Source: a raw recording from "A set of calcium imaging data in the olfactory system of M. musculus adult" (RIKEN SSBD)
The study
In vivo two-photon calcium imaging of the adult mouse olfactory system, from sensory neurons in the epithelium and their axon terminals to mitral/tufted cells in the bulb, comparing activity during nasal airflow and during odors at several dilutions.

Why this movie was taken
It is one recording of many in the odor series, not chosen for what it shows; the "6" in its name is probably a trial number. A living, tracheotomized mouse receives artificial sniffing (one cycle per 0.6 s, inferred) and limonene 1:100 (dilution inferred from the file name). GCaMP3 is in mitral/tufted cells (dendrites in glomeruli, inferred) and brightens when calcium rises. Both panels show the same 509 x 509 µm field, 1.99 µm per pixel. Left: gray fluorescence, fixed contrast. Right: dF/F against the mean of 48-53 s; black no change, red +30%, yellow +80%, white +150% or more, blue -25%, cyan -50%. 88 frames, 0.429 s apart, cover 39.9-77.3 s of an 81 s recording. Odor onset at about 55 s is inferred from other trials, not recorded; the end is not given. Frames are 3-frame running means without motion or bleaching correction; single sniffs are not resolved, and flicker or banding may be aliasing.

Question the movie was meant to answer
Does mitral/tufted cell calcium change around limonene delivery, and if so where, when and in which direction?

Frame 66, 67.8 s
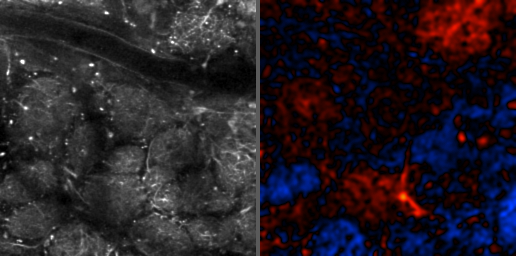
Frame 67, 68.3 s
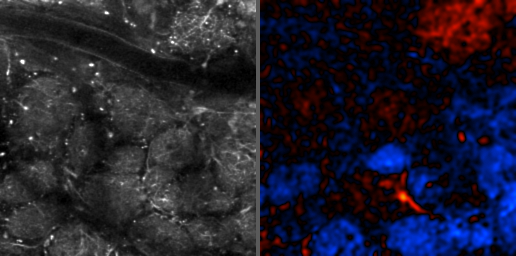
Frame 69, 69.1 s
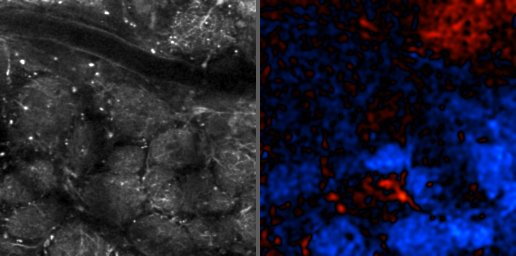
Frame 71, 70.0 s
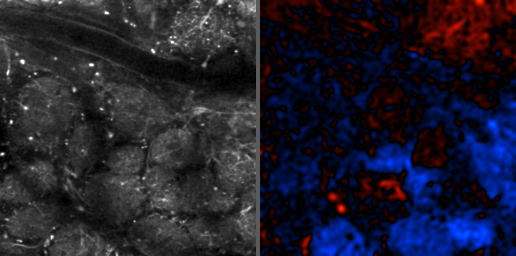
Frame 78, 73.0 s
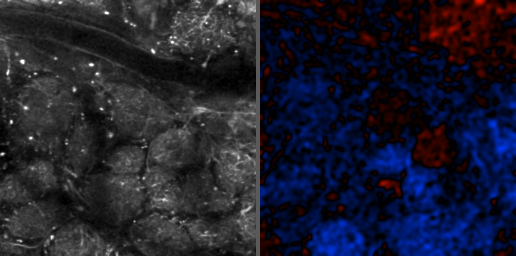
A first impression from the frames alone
Post-odor undershoot does not scale with the preceding excitation. Seen: the large glomerulus, among the strongest at 56.7 s, ends near or only slightly below reference. The small central one reaches about -22%. The inner weak responder, excited far less, shows one of the clearest and longest deficits, still present at 77.3 s. The fibrous one, peaking near 80%, also drops to about -22%. Inference: undershoot is not just a calcium-dependent after-effect in the tufts. It may reflect how much airflow drive each glomerulus had to lose, receptor-specific adaptation, or selective lingering inhibition. A bright process crossing the large glomerulus could mask part of its deficit.

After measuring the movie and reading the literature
Dip after odor occurs in airflow-driven glomeruli
After an odor ends, some smell-processing clusters in one mouse's brain dim below their resting level; all 8 that had been pulsing strongly with plain airflow and were excited by the odor dipped clearly, while none of 6 weakly pulsing ones did, including one of the clusters most strongly excited by the odor.

When limonene ends, several glomeruli fall below their pre-odor level for about ten seconds. The reader said this dip does not follow the preceding excitation. As a contrast between glomeruli that is right: a large glomerulus and a bottom-middle one both peak near +135%, yet the first ends at -1.5% with bright processes masked and the second at -17%, while a responder peaking at +54% dips 14%. Two repeat trials in the same field give the same map. The vessel stays flat and drift is negligible. As a general rule it is too broad, as shown below.

Three explanations were offered. Receptor terminals and an airflow-off recording, which would decide among them, were not available. But the movie does carry a measure of airflow drive. A 0.6 s sniff sampled every 0.429 s should appear as a slow beat near 0.66 Hz, and such a beat is there, strong in some glomeruli and absent in the vessel. Of 14 distinct excited regions, all 8 with a strong pre-odor beat dip clearly and none of the 6 with a weak beat does; the cuts were chosen afterwards. Small tiles drawn without reference to glomeruli agree (rho -0.90), and no shifted map matches that. Beat in two trials predicts the dip in the third, also after control for brightness and excitation. The three-frame averaging does not create the link in simulation, and it remains in absolute units.

Against a simple reading, beat does not rank the dip among the 8 strongly beating regions (rho -0.45, p 0.26). Integrated excitation does (-0.81), and it has no such effect in the weakly beating 6. Drive seems to decide who dips, and excitation how deeply. The one suppressed glomerulus fits: it beats strongly, was not excited and does not dip. Barely excited left-edge tissue fits less well, dipping 7%.

The suppressed glomerulus keeps its beat after the odor, so airflow did not stop, while the beat falls in 8 of 8 dippers. Temporary desensitization of receptor neurons shared by odor and air would produce this; lingering inhibition in the bulb or a floor set by any basal activity could too. None of these causes is tested.

Airflow-dependent basal maps (PMC13116878) and peripheral habituation (PMC4585128) are known. Their link through the post-odor dip was not found in print, but the source paper could not be opened. The evidence is one field, one odor and three trials.

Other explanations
1. Calcium-dependent after-effect in the tufts. For: among the 8 strongly beating regions dip follows integrated excitation, rho -0.81. Against: the large glomerulus has among the largest responses and almost no dip; the 6 weak-beat regions show no such relation (+0.66, n.s.). As sole cause about 0.1; as contributor about 0.4.

2. Receptor-specific adaptation of a shared odor/airflow pathway. Preferred mechanism, 0.4. For: dips only where both odor excitation and airflow drive exist; graded by excitation within that class; beat reduced afterwards; long-odor habituation was peripheral in PMC4585128. Against: no terminal recording.

3. Selective lingering inhibition in the bulb. For: PMC8474650 reports output adaptation beyond input. Against: the strongly beating suppressed glomerulus does not dip. Not excluded, about 0.25.

4. Floor or general basal activity rather than airflow. A glomerulus with little resting activity cannot fall. Static background in F0 alone is disfavored: the large glomerulus has among the largest dF/F, and beat still predicts dip in absolute units (dF x F0: -0.85, 14 regions) and after partialling brightness. F0 itself correlates with dip (-0.37 to -0.60 over tiles). About 0.2 that basal activity of any origin is the real variable.

5. Masking, drift, bleaching, airflow change or processing. Under 0.05. Frame averaging: a noise simulation with the same 3-frame mean and brightness-scaled noise gives rho centered at -0.02, 95% -0.54 to 0.53, versus -0.86 seen.

6. Slow tail hiding the dip in the large glomerulus. It stays near -0.03 at 76-77.3 s, so a small part at most.

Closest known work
Nearest opened: PMC13116878 (passages): stable glomerulus-specific basal activity map, partly airflow-driven. Same: glomeruli differ in airflow-dependent basal activity. Left as new: that this activity decides which excited glomeruli dip after an odor.
- PMC4585128 (passages opened): prolonged odor reduces later glomerular responses for minutes, attributed to periphery. Differs: test-odor responses, not resting airflow activity.
- PMC8474650 (passages opened): mitral/tufted adaptation exceeds input adaptation. Differs: not offset undershoot.
- PMC8059884 (passages opened): mitral/tufted suppression often accompanies reduced glutamate drive. Differs: mainly during odor.
- PMC4219419, PMC5719977 (opened for terms): no match for undershoot, offset or below baseline.
- PMC7378796, PMC6597857, PMC3610170 (search entries only): respiration- or inhalation-linked bulb activity.
- From memory, a lead only: receptor-neuron mechanosensitivity uses the odor cAMP pathway, which would predict cross-adaptation.

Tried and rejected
Against the reading
- Beat as a graded predictor within the strongly beating class: rho -0.45, p 0.26 (8 regions); -0.37 (6 excited); rejected.
- All 16 regions: beat -0.53, weaker than integral -0.64, because the suppressed glomerulus beats but does not dip.
- Excluding the large glomerulus, excited regions including fragments: beat rho -0.62, p 0.08, integral -0.78 (Pearson: beat -0.91, integral -0.63).
- Drop in beat amplitude vs dip: -0.30. Post/pre beat ratio vs dip: +0.69, p 0.058, 8 regions, right direction but not significant.
- Barely excited high-beat tiles also dip, -0.07.
- Control frequency 0.75 Hz, within the beat's bandwidth, -0.77; 0.58 Hz -0.49; 1.05 Hz -0.11.
- Post-odor beat also predicts the dip, -0.80, so it is partly a stable trait of the tissue.

Also tried: broad pre-odor SD (r -0.91, mixes slow decline, noise and beat); resting brightness; response sag (-0.73 excited, -0.29 all); odor-period beat (-0.64). A first decode set white pixels to zero; fixed before every number quoted.

